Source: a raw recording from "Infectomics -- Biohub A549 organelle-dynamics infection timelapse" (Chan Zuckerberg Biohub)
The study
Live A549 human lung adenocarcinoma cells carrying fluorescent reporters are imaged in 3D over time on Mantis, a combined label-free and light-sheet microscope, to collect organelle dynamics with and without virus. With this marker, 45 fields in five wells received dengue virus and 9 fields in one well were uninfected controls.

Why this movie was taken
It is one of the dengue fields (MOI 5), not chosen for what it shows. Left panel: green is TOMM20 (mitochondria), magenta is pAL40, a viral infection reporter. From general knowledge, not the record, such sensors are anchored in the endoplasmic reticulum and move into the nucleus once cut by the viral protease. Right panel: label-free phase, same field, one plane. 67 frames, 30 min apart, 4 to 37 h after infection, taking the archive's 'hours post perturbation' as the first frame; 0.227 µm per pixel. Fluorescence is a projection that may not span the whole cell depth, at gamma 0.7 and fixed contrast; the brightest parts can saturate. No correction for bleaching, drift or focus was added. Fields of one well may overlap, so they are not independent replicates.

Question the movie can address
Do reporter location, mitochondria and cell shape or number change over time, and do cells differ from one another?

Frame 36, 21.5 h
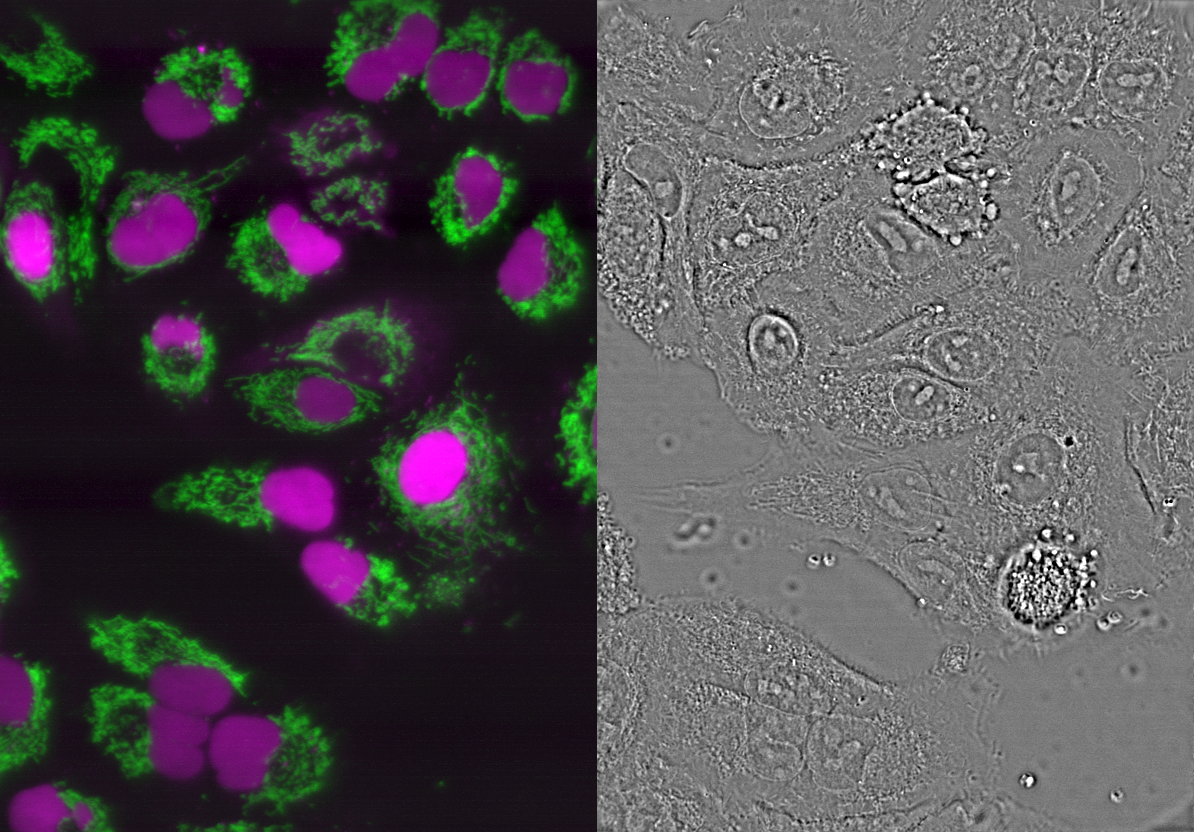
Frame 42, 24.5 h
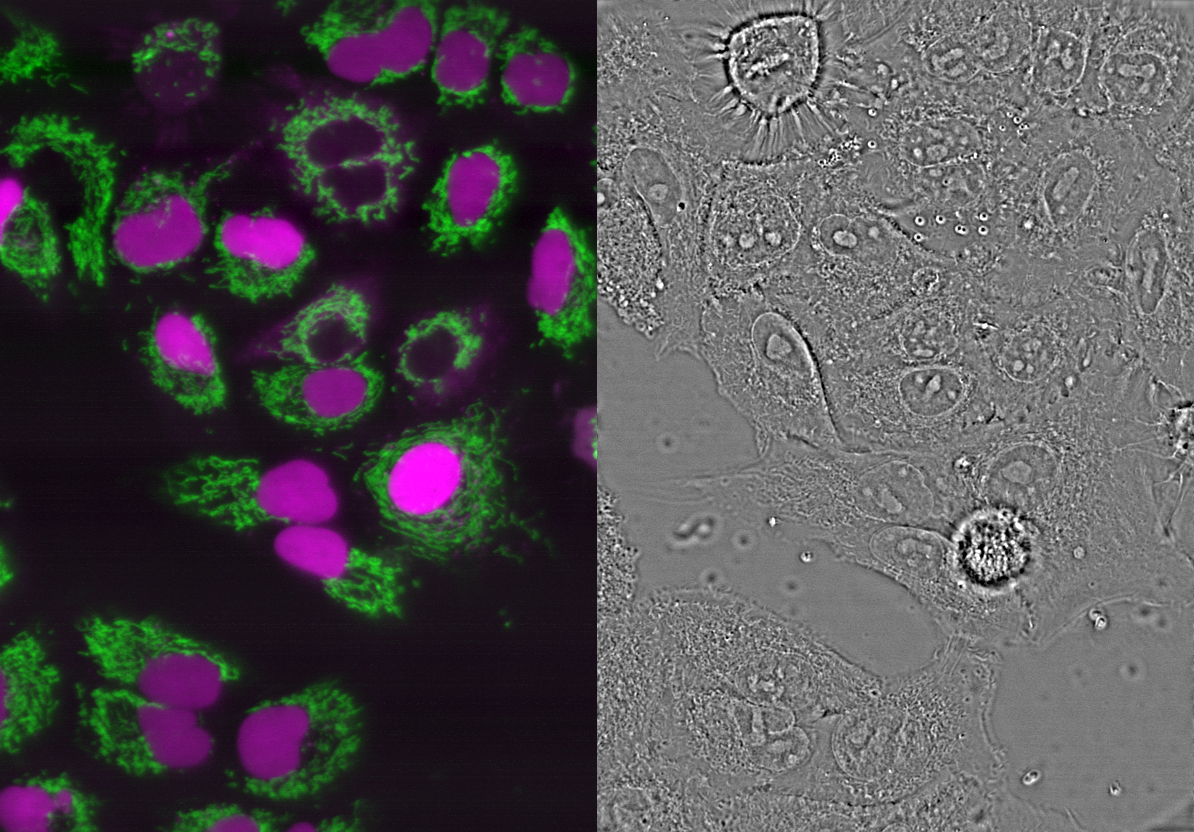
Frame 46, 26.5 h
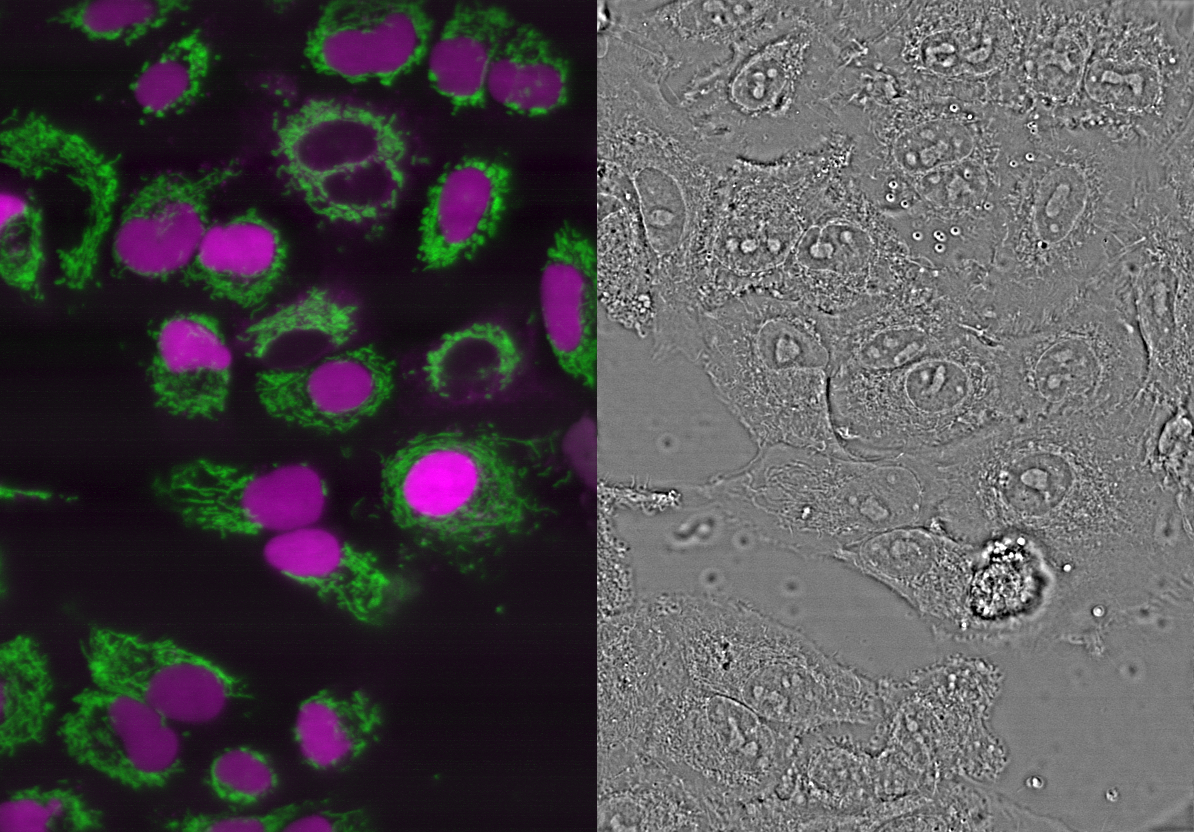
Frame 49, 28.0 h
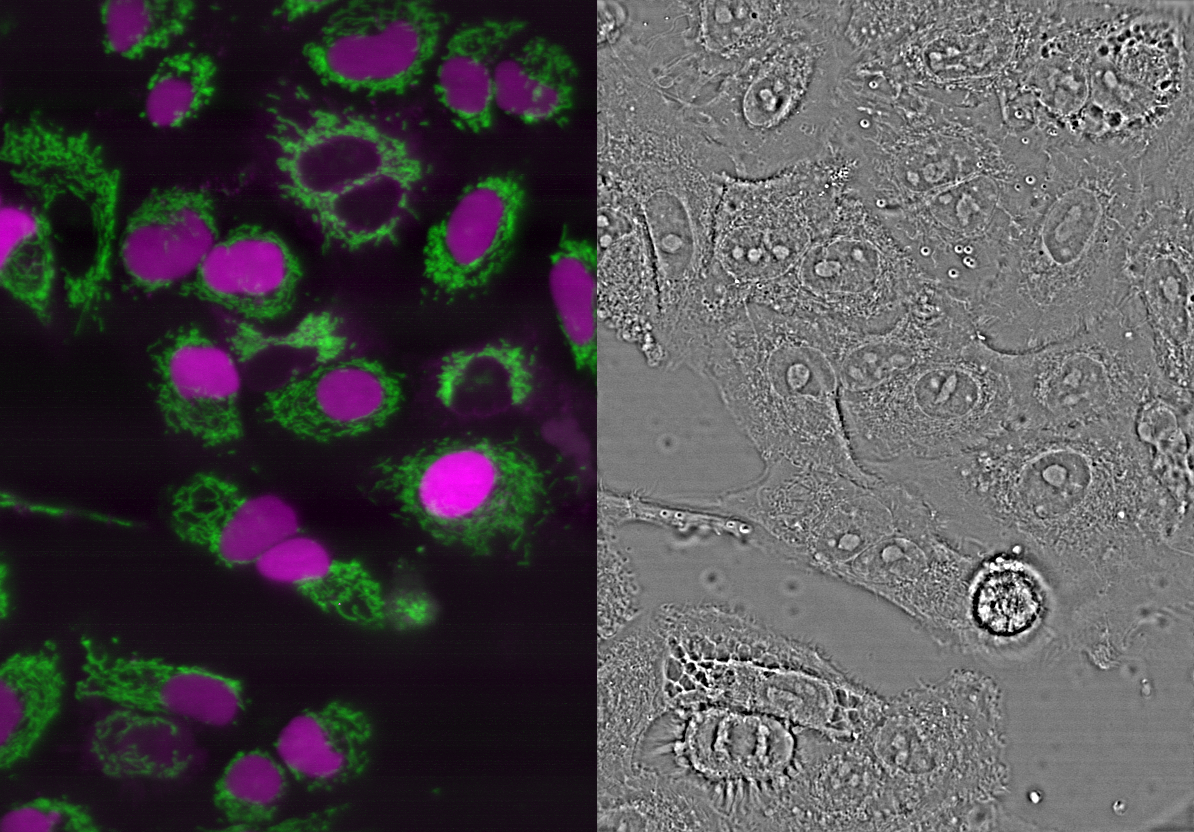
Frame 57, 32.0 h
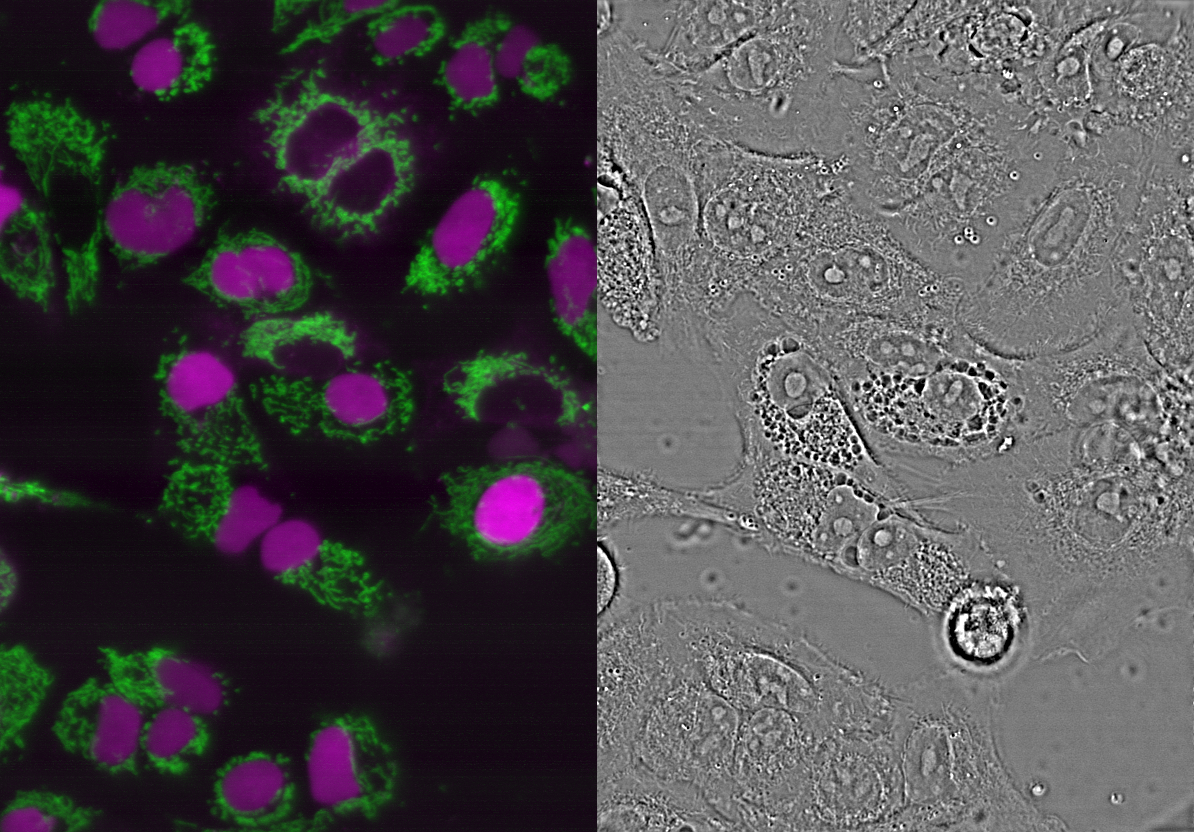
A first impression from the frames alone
Two adjacent lineages keep sensor out of the nucleus to 37 h, through mitosis, amid positive neighbours. Seen: both mothers carry cytoplasmic pAL40 comparable early on to cells that later relocate it. Both divide (21.5 h and 24 h), and their daughters' nuclei remain dark to 37 h, with pAL40 still visible around the upper pair. Open mitosis mixes nucleus and cytoplasm, so soluble cleaved fragment would be expected to be captured in the new nuclei, as in positive sisters. Inference: almost no cleavage occurred, from no infection, a block before translation, or an uncleavable sensor. Contact with sensor-positive cells for over 20 h without conversion also bears on spread.

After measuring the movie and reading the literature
Some cells never switch their dengue sensor
In a dish given a high dose of dengue virus, two cells and their four daughters kept the infection sensor out of their nuclei until 37 hours, as uninfected cells do, although the sensors of touching neighbours had switched within the first day.

The cause of this pattern cannot be tested here: there is no viral antigen, interferon marker or test that the sensor can be cut in these cells. What can be tested is whether the sensor stayed out of the nucleus, and it did.

Dengue cuts its proteins apart with its own protease. The pAL40 sensor is thought to sit on the endoplasmic reticulum and release a nuclear-seeking fragment when that protease is active. In this field most cells switch during the first day. Two mothers do not; they divide at about 21.5 h and 24 h, and 4 of 4 daughters keep dark nuclei while in view. Their nuclear/cytoplasmic ratios are mostly 0.3-0.7, while two neighbours that started at 0.40 and 0.59 reach 2.6 and 5.8 by 13.5 h and about 16-22 at the end. Two readings near 0.9 in the central lineage go against the pattern; absolute nuclear signal was low in both (0.095 and 0.031), the first reversed within an hour, and the second reflects a cell that has lost most of its sensor. One control nucleus read 1.04 in the same way.

Could mitosis reveal hidden cut fragment, as the first reader argued? One measured pair in well B4 says so. A converted cell's signal spreads through the dividing cell and is in both daughter nuclei at the first frame after division (0.44, 0.31); the unconverted cell beside it gives 0.06-0.09, falling to 0.04-0.05. Over three wells, 4 of 4 traced negative divisions gave 8 of 8 dark daughters.

Unconverted cells are present in 5 of 5 dengue fields, from one nucleus at an edge (B2) to at least 14 (A4), counted by eye. They resemble cells of the one control field opened. The projection cannot explain this: overlying cytoplasm would brighten nuclei, and dark and bright nuclei share frames.

The best explanation is ordinary: these cells were not productively infected (about 80%, inference). A549 cells given dengue at MOI 10 left about 40% uninfected, and these were thought to keep growing (PMC4697809). Interferon could protect some, since that study found its action uneven, but nothing here measures it. An uncuttable sensor remains possible (about 13%). Dark daughters do not show inherited resistance, and absence of conversion beside positive cells says little about spread, since released virus and late conversion rates were not measured.

What is left as new is small: a direct view of unconverted cells dividing and staying unconverted. A published sensor of this type reported the timing of translocation, but the passages read do not discuss non-converters or mitosis (PMC9640912).

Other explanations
1. Interferon-protected or otherwise early-blocked cells (one form of the best explanation). Needed test: interferon marker; not available. For: A549 cells respond to interferon; no late conversion was noticed by eye in these four daughters; negatives cluster in A4. Against: no direct evidence; clustering may be clonal, local access or chance, and clustering was not tested statistically. As sole cause about 20%.
2. Uncleavable or mis-sorted sensor in an infected cell. Needed test: antigen staining; not available. For: expression varies widely (a very dim A4 cell; a far-left main cell with almost no visible sensor); daughters would inherit it; C begins dimmer than its neighbours. Against: location and N/C begin in the converters' range; negatives occur in all five fields, though one stable cell line could give that too. About 13%.
3. Infected, with protease too low or too late to see by 37 h. Against: daughters' nuclear signal ends flat or lower; the brief rise in C at frame 37 reversed by frame 39. About 5%.
4. Cleaved fragment lost by degradation or bleaching. Against: neighbours keep theirs for about 20 h. About 1%.
5. Focus or projection artefact. Against: dark and bright nuclei side by side in many frames. About 1%.

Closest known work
Nearest: PMC4697809 (opened by passages): dengue in A549 with live virus and interferon-response reporters. Same: cell line, virus, high MOI, cell-to-cell heterogeneity; about 40% uninfected at MOI 10 without interferon; growth of uninfected cells inferred from STAT2 recovery after 26 h; stochastic interferon response. Differs: virus-encoded reporter and immunostaining, not a protease sensor; in the passages read, no negative cells followed through division. What is left as new: four traced divisions showing directly that unconverted cells divide and stay unconverted.
PMC9640912 (opened by passages): ER-anchored dengue protease sensor in U2OS, MOI 10, 20 h of imaging; translocation from about 8 h, half-maximal about 14 h, none in mock cells. The passages read do not discuss persistent non-converters or mitosis.
PMC5697845 (opened by passages): NS3-cleavage/Cre biosensor, MOI 5; percent positive correlates with titre; population readout.
PMC9682998 (opened by passages): interferon-primed bystander A549 cells resist influenza after RSV; a precedent for rival 1 with other viruses.

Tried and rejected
- Automatic counting of bright compact nuclei across movies: failed its control. It found 4-32 objects in the uninfected field, from bright cytoplasm, so fields were scored by eye.
- High N/C readings: C at frame 37 (0.91), C's daughter at frame 67 (0.90), one control at frame 67 (1.04). Read as low-contrast cases, because nuclear signal stayed at or below 0.095; none was followed by accumulation where later frames exist.
- Apparent reversal in A4 (bright nucleus at frame 36, two dark nuclei at 42): traced frame by frame. The positive cell dies at frames 41-42 and its negative neighbour divides; not a reversal.
- Not run: complete tracking, conversion-time distribution, second-round infection rate, test of spatial clustering. The lack of late conversion is therefore a by-eye statement about the named cells.

